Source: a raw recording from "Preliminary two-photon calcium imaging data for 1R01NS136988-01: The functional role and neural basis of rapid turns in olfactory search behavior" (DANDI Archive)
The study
In the fly's central complex, GLNO neurons relay self-motion information through the paired noduli to the EPG compass neurons, which track heading. The authors image GLNO neurons in tethered flying Drosophila during mechanical or visual stimulation simulating rotation at different speeds, to ask how mechanosensation contributes to estimating self-rotation during flight saccades.

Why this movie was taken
It is one of many recordings, from the visual yaw motion set, and was not chosen for what it shows. The fly is a 3-day-old female (UAS-GCaMP7f;UAS-tdTomato x Gal4-R76E11). Left panel: GCaMP7f, brighter with calcium. Right panel: tdTomato, an activity-independent reference, same field. Channels were assigned from their dynamics because the file's labels appear swapped. The two noduli lie one above the other; which is the fly's left is not stated, and the picture may be rotated or mirrored. Excerpt of raw frames 706-1647 of 3034, 6 averaged per frame (about 0.38 s), 0 to 59.69 s; background subtracted, smoothed, enlarged 4x, fixed contrast for each panel. No correction for motion or bleaching. Stimulus times, wing movements and scale are not given.

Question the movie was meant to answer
Does GLNO calcium in the two noduli change during a session with visual yaw motion, and if so how, where and when?

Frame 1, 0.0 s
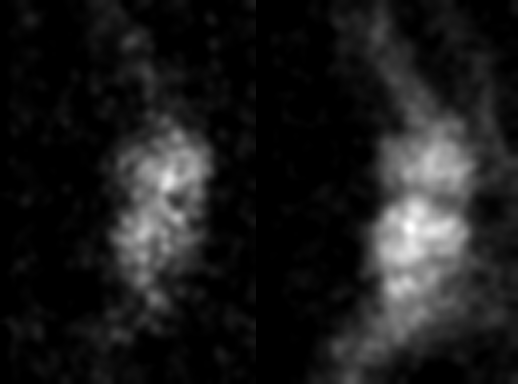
GLNO neurons carry self-motion signals into the paired noduli, small neuropils of the central complex. In the connectome their axon terminals there contact P-EN neurons (PMC9477501), which push the EPG heading bump around the compass, and P-EN calcium itself flip-flops between the noduli as walking flies turn left and right in darkness (PMC5440168). A difference in GLNO activity between the two noduli could therefore signal the direction and speed of a turn, and visual yaw motion tests whether image rotation alone can drive it.

The tdTomato reference shows the anatomy: two adjoining noduli packed with labelled GLNO arbor, and fainter neurite bundles running away from each, probably toward the lateral accessory lobe and gall on either side, where this neuron type has its input arbors (PMC6283239). GCaMP7f signal is confined largely to the same two arbors and faint in the bundles, so most of the detectable calcium is in the terminals.

At this moment both noduli hold moderate calcium at nearly equal brightness, even though the lower has about 1.3 times the tdTomato. That mismatch suggests more calcium per labelled arbor in the upper nodulus, but the two sides could also differ in their expression of each protein. The fine mottling within each nodulus is mostly photon noise. With no stimulus times, one frame cannot say whether this is resting tone or a response already under way; changes against this starting balance will be informative.

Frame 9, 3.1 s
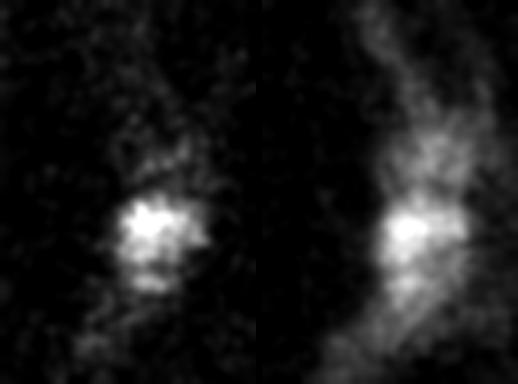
The GLNO population swings first toward the upper nodulus, then flips to the lower one. By 0.4 s the upper terminals gain about a quarter more calcium as the lower ones lose it, and by 0.8 s the lower side has about half its opening level and the upper is roughly twice as bright. Upper calcium then sags, taking the two sides together to a low point at about 1.5 s, and briefly recovers at 1.9 s. Between 1.9 and 2.7 s the lower nodulus rises sharply as the upper falls to a faint trace, and by 3.1 s the lower has climbed further.

The upper arbor keeps its tdTomato, so its dimming is not tissue leaving the focal plane. The lower tdTomato brightens only slightly, perhaps from GCaMP7f bleed-through or slight movement, too little to explain the calcium rise.

Opposite changes in both directions suggest push-pull coding: tonic activity on each side lets a turn excite one set of GLNO neurons and suppress the other. Visual yaw could be driving this, but so could the fly's own attempted turn; without stimulus or wing records they cannot be separated.

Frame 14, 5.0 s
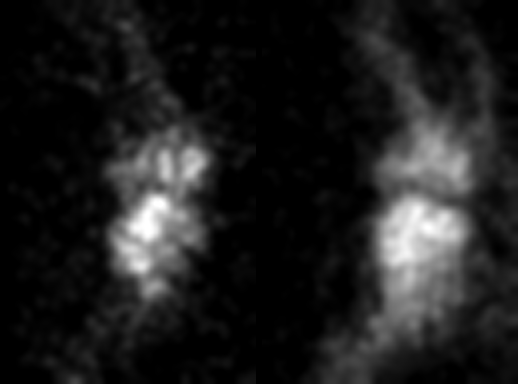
The asymmetric episode ends, and calcium returns to the GLNO terminals of both noduli. The lower terminals stay strongly loaded until about 3.4 s, then lose about a third of their signal by 4.2 s while the upper ones remain nearly silent. From 4.6 s the upper terminals refill, and by 5.0 s the lower ones have risen again too, leaving both active. The lower is still brighter, but for its denser tdTomato the two sides are about equally loaded. The tdTomato arbors change far less, apart from a slightly sharper boundary between the noduli that suggests a small shift, so movement cannot explain this sequence.

The upper side did not rebound as the lower fell, and both later rose together. That weakens a strict push-pull reading: opposing turn signals may ride on a drive shared by both sides, perhaps flight state or arousal. The lower decline probably reflects reduced spiking, blurred by calcium clearance and GCaMP7f's decay. The upper recovery could be release from inhibition or renewed excitation; calcium alone cannot distinguish them.

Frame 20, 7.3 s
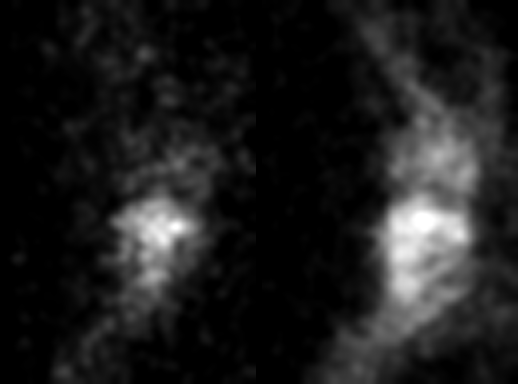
The GLNO terminals swing again toward the lower nodulus, repeating the earlier asymmetry in a milder, more drawn-out form. Lower calcium climbs from 5.0 s to a peak near 5.7 s while the upper terminals dim. The upper side then holds a modest level until about 6.1 s and fades to a trace by 6.9 s, as the lower declines gradually but stays clearly ahead at 7.3 s.

The early divergence fits opposing turn signals; the later joint fall fits waning shared drive, so the two-component reading from 5.0 s survives. The lower decline, spread over about 1.5 s, is probably slower than GCaMP7f decay alone would give, suggesting that firing tapers rather than stops abruptly.

The upper tdTomato persists, so its calcium loss is real. The lower arbor's outline changes by 7.3 s, suggesting a small tissue shift that may contribute to its last dimming. Two similar episodes could reflect repeated yaw stimuli or repeated turn attempts, but are too few to establish a rhythm.

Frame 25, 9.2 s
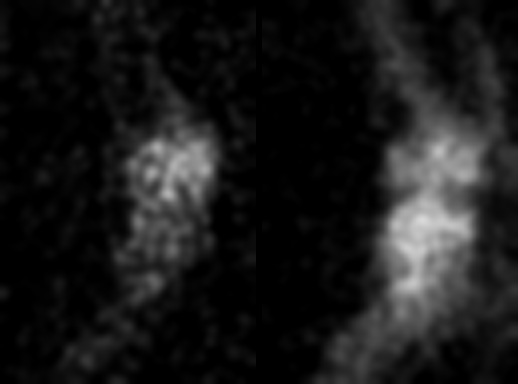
The GLNO terminals hand the lead back to the upper nodulus, first through a joint recovery and then an exchange. Upper calcium roughly doubles in one step between 7.3 and 7.7 s while the lower side stays strongly loaded and gains slightly. The upper side then eases back, leaving the lower ahead through 8.4 s. By 8.8 s the lower has lost almost a third of its signal while the upper barely changes, and at 9.2 s the upper terminals surge as the lower ones dim further, until the upper is nearly twice as bright.

Upper tdTomato changes far less than this, so its rise is calcium. Lower tdTomato weakens modestly, so a slight shift or less GCaMP7f bleed-through may contribute, but it cannot explain a reversal.

This sequence again mixes shared and opposing changes, supporting two superimposed drives. At 9.2 s the upper terminals are as loaded as at the start while the lower ones hold about half their opening calcium. That fits a turn signal of opposite sign better than a simple return to the opening balance, although release from the lower-favoring signal could contribute.

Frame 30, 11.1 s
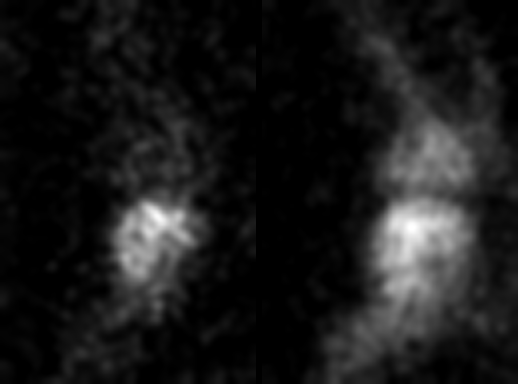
The GLNO population holds its upper-favoring state for about 0.7 s, then enters a third lower-favoring episode by a slow drift and a fast step. Upper calcium stays high from 9.2 through 9.9 s while the lower reaches its low at 9.6 s, with less than half the upper's brightness. The lower side is already recovering at 9.9 s; by 10.3 s the upper has dropped by about a third and the lower is modestly brighter, and it gains further at 10.7 s. By 11.1 s lower calcium has jumped while the upper has fallen to a trace.

A high upper level held over a weak lower side is more than a brief overshoot, so it probably reflects continued upper firing, as expected of an opposite turn signal. The abrupt final split again fits push-pull input, probably with upper firing nearly stopped, since so quick a drop leaves little beyond calcium clearance and GCaMP7f decay.

The tdTomato arbors change much less than calcium, so a small shift or bleed-through may contribute but cannot produce the flip. Splits near 2, 5 and 11 s are unevenly spaced, leaving both visual yaw and self-generated turn attempts possible.

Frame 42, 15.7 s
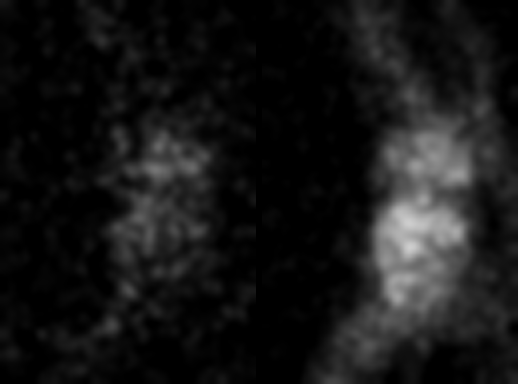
The GLNO terminals first abort the third lower-favoring episode, then hold a fourth much longer. By 11.9 s the lower nodulus has lost much of its calcium and the upper has refilled to a slight lead. By 12.6 s the split is back, and the lower terminals stay strongly loaded through 14.2 s while the upper remain near silent. The lower then falls by 14.9 s, before the upper shows clear recovery, and by 15.7 s both sit at a low, nearly balanced level.

A plateau of at least 1.6 s probably needs continued firing, because GCaMP7f would decay noticeably after one brief burst. A single saccade, typically a fraction of a second in other studies, is therefore an unlikely cause; sustained visual yaw or prolonged turning effort fits better. The exit repeats the one near 4.2 s, with the lower falling before the upper recovers, suggesting that suppression outlasts excitation. Both tdTomato arbors persist, so the weak final calcium probably reflects low shared drive.

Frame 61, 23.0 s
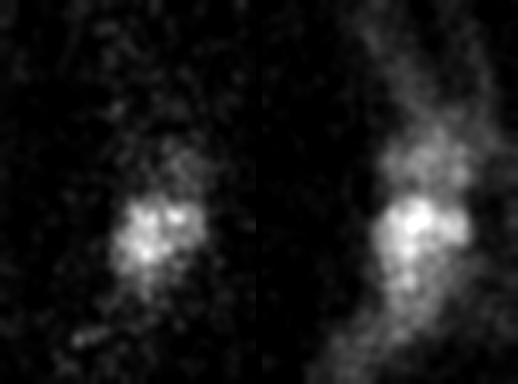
The GLNO terminals make a slow upper-favoring swing, pass through a low balance, then enter another strongly lower-favoring episode. From 15.7 s the upper side gains unevenly, with the two sides nearly matched at 18.0 s. By 19.9 s upper calcium is twice its 15.7 s level and the lower has fallen to a trace, about as low for its arbor as the upper side becomes in the opposite splits. This build-up over about two seconds, with one side silenced, fits a turn signal of opposite sign better than tonic tone.

The upper side then fades, reaching a low level by 21.4 s, while the lower recovers only a little. Both stay modest through 22.2 s before the lower rises steeply at 22.6 and 23.0 s. Loss of upper drive therefore precedes strong lower excitation by about a second, suggesting partly separate inputs.

Lower tdTomato also brightens, so a shift or bleed-through probably contributes, but the calcium rise is much larger. Calcium more than doubles both in the compact part of the lower arbor and in its taper toward the neurite bundle, so the whole terminal field takes part, although the taper stays dimmer.

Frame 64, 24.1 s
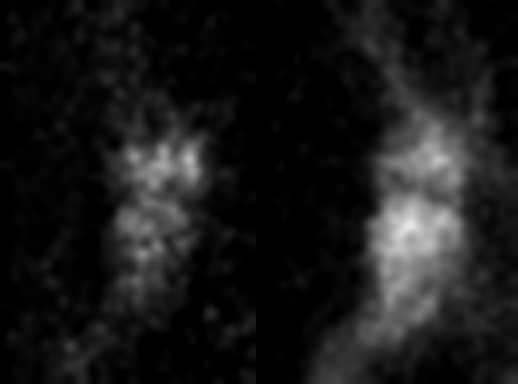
The GLNO terminals hold the lower-favoring state, then swap to an upper lead in one abrupt step. The lower nodulus stays heavily loaded from 23.0 through 23.7 s while the upper keeps only a trace. By 24.1 s the lower terminals have lost almost half their signal and the upper have refilled to more than twice theirs.

A fall this large between samples about 0.4 s apart suggests that lower firing dropped sharply, since GCaMP7f takes about 0.28 s to fall by half in other fly neurons (PMC10060165). The upper refilling requires renewed calcium entry, probably from resumed spiking. The swap within one sampling interval fits the release of a common push-pull signal. It also limits the 15.7 s idea: suppression does not always outlast excitation, so the two inputs can end together or separately.

Lower tdTomato dims modestly and upper tdTomato brightens slightly, so a small shift or bleed-through may exaggerate the swap but is unlikely to produce it. The upper lead is modest in brightness but larger per labelled arbor, so this could be release from the lower-favoring signal or the start of one of opposite sign.

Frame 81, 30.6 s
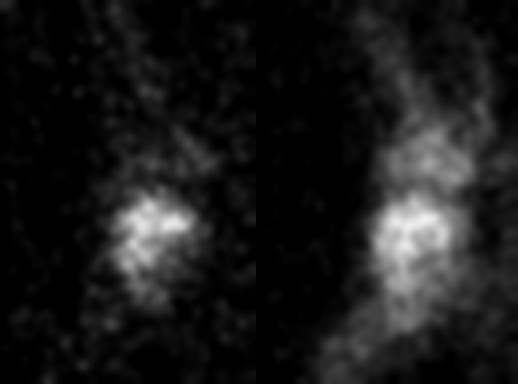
The GLNO terminals hold a long upper-favoring state, slump on both sides, surge again in the upper nodulus, then flip. From 24.5 to 26.8 s the upper stays strongly loaded at about twice the brightness of the lower, or about three times for its arbor. Both sides reach a low balance by 28.7 s, chiefly because the upper fades. By 29.1 s upper calcium has more than doubled in one step while the lower stays weak. The upper then declines to 30.2 s, and by 30.6 s the lower is heavily loaded over a trace in the upper.

An upper plateau of over two seconds needs continued firing, so this is probably a sustained turn signal of opposite sign rather than resting tone. The upper jump at 29.1 s came with no further lower loss, so excitation of one side does not require a matching change in the other. The slump could be waning shared drive, perhaps with flight state, or simply the gap between two upper signals.

Lower tdTomato stays strong while its calcium is faint, so that loss is real. At 30.6 s upper tdTomato barely dims, so movement cannot account for the flip. Upper calcium began to fall about a second before the lower surged.

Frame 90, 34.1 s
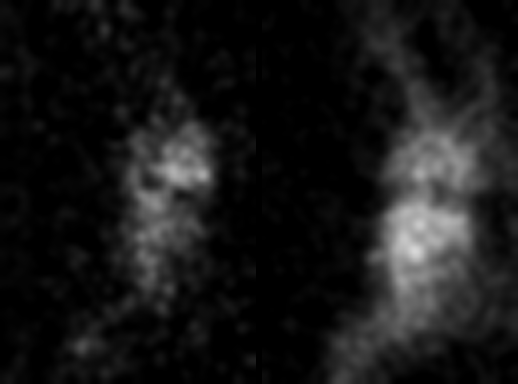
The GLNO terminals hold the lower-favoring state for about three seconds, then release it in a slow phase followed by a fast swap. Lower calcium builds from 30.6 s to a plateau around 31.8 to 32.1 s and remains strong at 32.9 s, while the upper terminals keep only a trace. By 33.7 s the lower side has partly declined and the upper shows a weak recovery; by 34.1 s the upper holds a modest lead.

Such a long plateau again argues for continued firing under sustained yaw motion or turning effort, rather than one brief saccade. The slow phase probably reflects weakening turn drive, with lower excitation and upper suppression easing together. The final step suggests the remaining drive stopped quickly. Unlike the exits near 4.2 and 15 s, the upper recovery overlaps the lower decline, supporting the idea that the two inputs can end together or separately.

Lower tdTomato dims only modestly at the swap, so movement cannot explain it.

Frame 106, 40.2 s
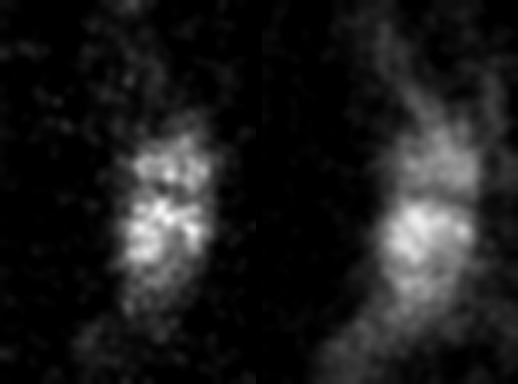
The GLNO terminals let an upper-favoring episode drain away, mount another, then fill together. The upper lead persists through 34.8 s over a lower side already at its floor; upper calcium then fades, leaving both nearly silent at 36.0 s while both tdTomato arbors persist. With the lower already low, this silence may mean that shared drive vanished, perhaps with a change in flight state or arousal, or only that the upper signal ended before a lower one began.

Upper calcium returns from 36.3 s and stays strong from 37.1 to 38.6 s while the lower stays mostly weak, much as near 26 s. So long a lead supports a genuine turn signal of opposite sign, from visual yaw or a turn attempt. By 39.0 s the upper has lost about a third of its signal but still leads.

Both sides then rise together, the upper steadily from 39.0 s and the lower steeply at 39.8 and 40.2 s, when both are loaded and the lower is brighter. Since the upper kept rising as the lower filled, this is true co-activation rather than leftover calcium. Strong shared excitation with a lower-favoring bias fits best, and argues again against pure push-pull.

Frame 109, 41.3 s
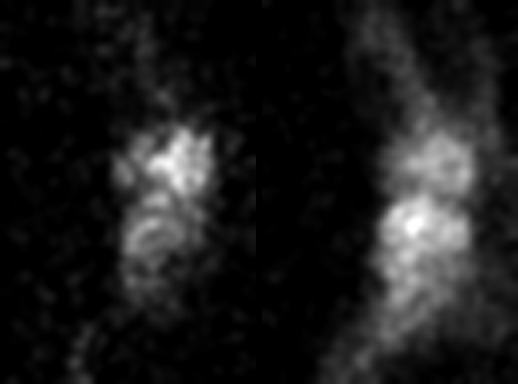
The GLNO terminals drift toward a lower-favoring state, then reverse in one abrupt step. From 40.2 to 40.9 s the upper nodulus gradually loses calcium while the lower stays heavily loaded, so the joint filling at 40.2 s gives way to a mild split without full upper silencing. By 41.3 s the upper terminals have surged above their 40.2 s level and the lower have lost over a third of their signal.

The upper rise requires new calcium entry, probably from a burst of spiking. Overshooting the earlier shared level suggests active excitation, perhaps a turn signal of opposite sign, rather than mere release from suppression, although a brief rebound is possible. The calcium left in the lower terminals may be unfinished clearance and GCaMP7f decay, so it does not show continued firing.

Lower tdTomato stays strong, so its calcium loss is real; upper tdTomato brightens by about a quarter, perhaps from bleed-through or a small shift, too little to explain calcium that rises by some 85%. The upper calcium is strongest where that arbor's tdTomato is densest, so it need not mark a separate subregion.

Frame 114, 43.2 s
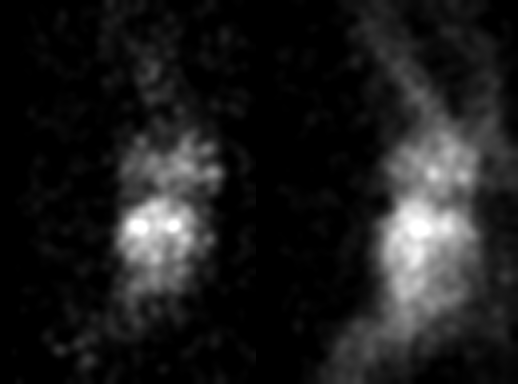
The GLNO population slides back toward the lower nodulus over about two seconds, this time without silencing the upper one. The upper surge is short-lived: its calcium eases by 41.7 s, while the lower terminals have yet to recover. The two sides are nearly matched by 42.1 s and the lower leads by 42.5 s. Both soften slightly at 42.9 s before lower calcium climbs clearly at 43.2 s, leaving the upper at a modest level.

The brief upper peak fits a short burst or rebound better than sustained drive, its fade probably mixing reduced firing with calcium clearance and GCaMP7f decay. The lower rise needs renewed calcium entry. Persistent upper calcium suggests a weaker turn signal riding on shared drive, so the imbalance looks graded rather than switching between two fixed states.

Upper tdTomato is nearly steady. Lower tdTomato brightens slightly at the end, so a small shift or bleed-through may exaggerate the last step. The two intense spots there may be photon noise, not distinct active terminals.

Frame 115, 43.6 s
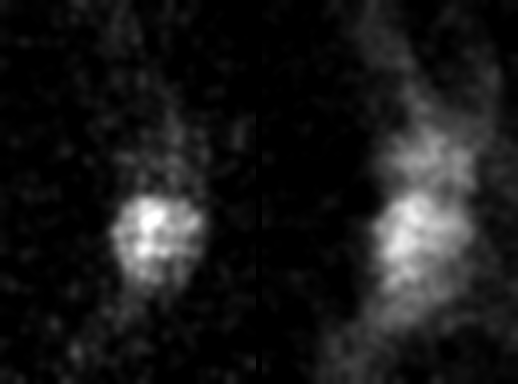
The GLNO terminals now complete the lower-favoring split: the upper nodulus drops from modest calcium to a trace in one step, while the lower stays about as heavily loaded as at 43.2 s. A loss this fast suggests that upper firing nearly stopped, leaving only calcium clearance and GCaMP7f decay.

The upper side therefore falls silent after the lower has risen, the reverse of the order near 21.8 s, where upper loss came first. With no fixed order, excitation of one side and suppression of the other are probably partly separate inputs rather than one rigid push-pull switch. The persistent upper calcium that I read as a weaker, graded turn signal at 43.2 s now looks at least partly like a stage in this transition.

Upper tdTomato dims slightly and shifts in outline but persists, so movement cannot explain the loss. The brightest lower spots have rearranged, favoring photon noise over distinct active terminals.

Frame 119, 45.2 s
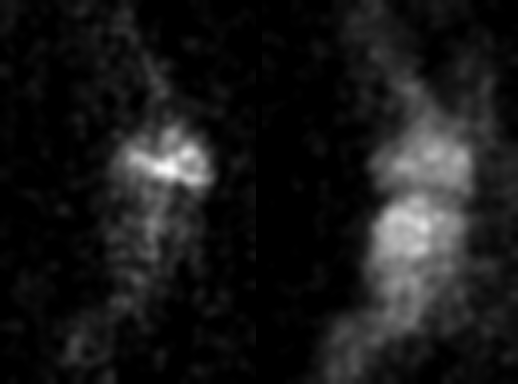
The GLNO population reverses its imbalance, crossing over gradually and then stepping to a strong upper-favoring state. The lower terminals stay heavily loaded at 44.0 s, then begin to lose calcium by 44.4 s as the upper ones refill. By 44.8 s both hold moderate calcium, the lower still brighter but the two about equal for their labelled arbor. By 45.2 s the upper has surged while the lower has dropped to a faint level.

The gradual first phase fits easing lower excitation and upper suppression, with clearance and GCaMP7f decay blurring the fall. The final step needs new upper calcium entry, probably a burst of spiking, as lower firing nearly stops. Unlike at 41.3 s, little lower calcium remains, so active opposing input fits better than rebound alone. The upper state now nearly mirrors the lower-favoring splits.

Lower tdTomato stays strong and upper tdTomato brightens only modestly, with a sharper boundary between noduli, so a small shift cannot explain the reversal.

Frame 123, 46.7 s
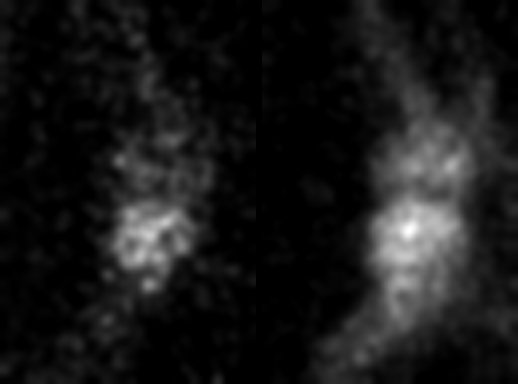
The GLNO terminals hold the upper-favoring state for roughly 0.7 s, then cross through near balance back to the lower nodulus. Upper calcium eases after 45.2 s but stays well ahead through 45.9 s while the lower remains weak. Because the upper shows no clear further decay between 45.5 and 45.9 s, continued firing fits better than one burst fading at GCaMP7f's decay rate.

By 46.3 s the upper has dimmed and the lower refilled to nearly match it; by 46.7 s the lower leads clearly and the upper is faint, though not silent. Such opposite changes suggest exchanged excitation and suppression, but the balanced sample averages 0.38 s and could blend two states or include leftover calcium.

Lower tdTomato stays strong while its calcium is weak, so that low is real; its later brightening may slightly exaggerate the reversal. Lower, upper, then lower leads within about 3 s could reflect alternating yaw directions or turn attempts.

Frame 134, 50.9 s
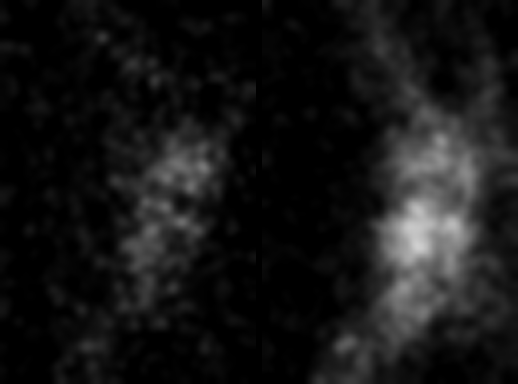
The GLNO terminals make two more lower-favoring excursions in quick succession, each followed by a return toward balance rather than a strong opposite swing. The upper nodulus takes a moderate lead by 47.4 s as lower calcium drains, and by 48.2 s the lower is modestly brighter. The lower is heavily loaded at 48.6 and 49.0 s, then loses much of that calcium by 49.4 s while the upper refills partly. By 49.7 s the lower has surged again over an almost silent upper, it peaks at 50.1 s, and by 50.9 s both are low and almost level.

Two peaks about 1.5 s apart, each episode lasting under about 1.2 s, suggest brief drives, unlike the sustained plateaus near 13 and 32 s, so this pathway can apparently carry both short and prolonged signals. Rapid turn attempts or short yaw stimuli could each produce them.

The weak final calcium probably reflects low shared drive, but the tdTomato arbors shift slightly and their boundary blurs at 50.9 s, so movement makes that last balance less certain.

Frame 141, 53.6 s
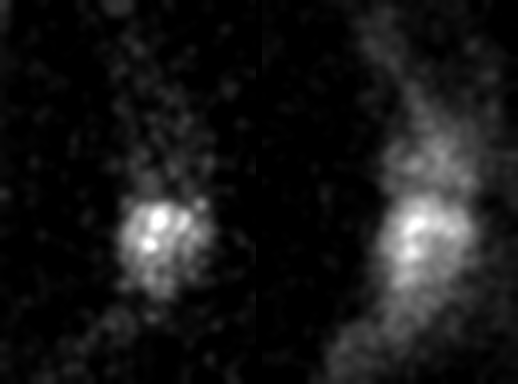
The GLNO terminals give the upper nodulus a clear lead for about a second, then return to a strong lower-favoring state by a slow drift and a fast step. Upper calcium rises by 51.3 s, peaks at 51.7 s and still leads at 52.4 s while the lower is faint. The two sides nearly match in brightness at 52.8 s, and the lower is ahead by 53.2 s as the upper fades. By 53.6 s the lower has surged and the upper holds a trace.

This repeats the pattern at 11.1 s: gradual rebalancing, then a burst of lower calcium entry, probably as turn drive grows. The lower terminals sank to their floor at 52.0 s during the upper lead, so that lead was probably an opposite turn signal of moderate strength rather than resting tone.

Lower tdTomato stays strong while its calcium is faint, so that low is real. Its brightening at 53.6 s is much smaller than the calcium rise. The bright calcium spots within the lower nodulus are probably photon noise over the dense arbor rather than distinct active terminals.

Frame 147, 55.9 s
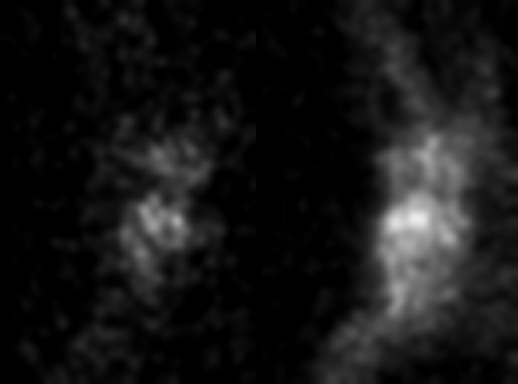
The GLNO terminals leave the lower-favoring state in two steps: lower excitation ends first, and upper activity returns about a second later. The lower nodulus stays heavily loaded through 54.3 s, loses over a third of its signal by 54.7 s and then holds an intermediate level, while the upper keeps only a trace. The upper terminals begin to refill at 55.9 s, still weakly, leaving the lower ahead.

This repeats the exits near 4.2 and 15 s and supports partly separate inputs, since silencing of the upper side can outlast strong excitation of the lower. An alternative is that shared drive sagged as the turn signal ended, keeping the upper side quiet until that drive returned. Lower calcium shows little further decline from 54.7 to 55.9 s, so continued weak firing is likelier than leftover calcium alone.

Both tdTomato arbors persist, so movement cannot explain the lower loss. The bright spots of 53.6 s rearrange within a sample or two, again favoring noise or small shifts.

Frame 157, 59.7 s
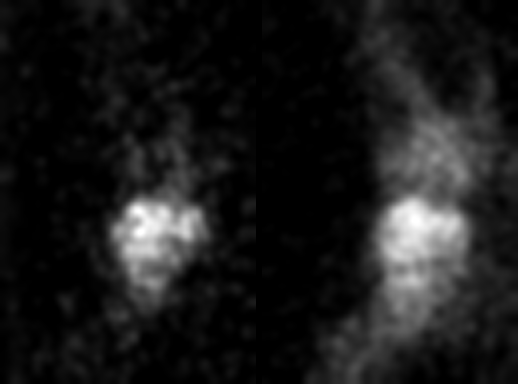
The GLNO terminals swing to a sustained upper-favoring state, then cross through balance to another strong lower-favoring one. By 56.2 s upper calcium has doubled in one step as the lower drops to a faint level, and the upper stays strongly loaded through 58.2 s with the lower at its floor. The upper refilling at 55.9 s was therefore probably the start of this swing, not simply a return to rest. A plateau of about two seconds needs continued firing and confirms that upper-favoring signals can be as prolonged as lower-favoring ones.

Both sides are modest and nearly level at 58.5 s, the lower leads by 58.9 s, and by 59.7 s it is heavily loaded over a trace in the upper. Lower tdTomato stays strong while its calcium is faint, so that low is real; a shift or bleed-through may exaggerate the last rise.

Over this minute, GLNO calcium in the two noduli shows opposing swings of variable length on a fluctuating shared level. Whether visual yaw or the fly's own turning drives them needs stimulus and wing records.

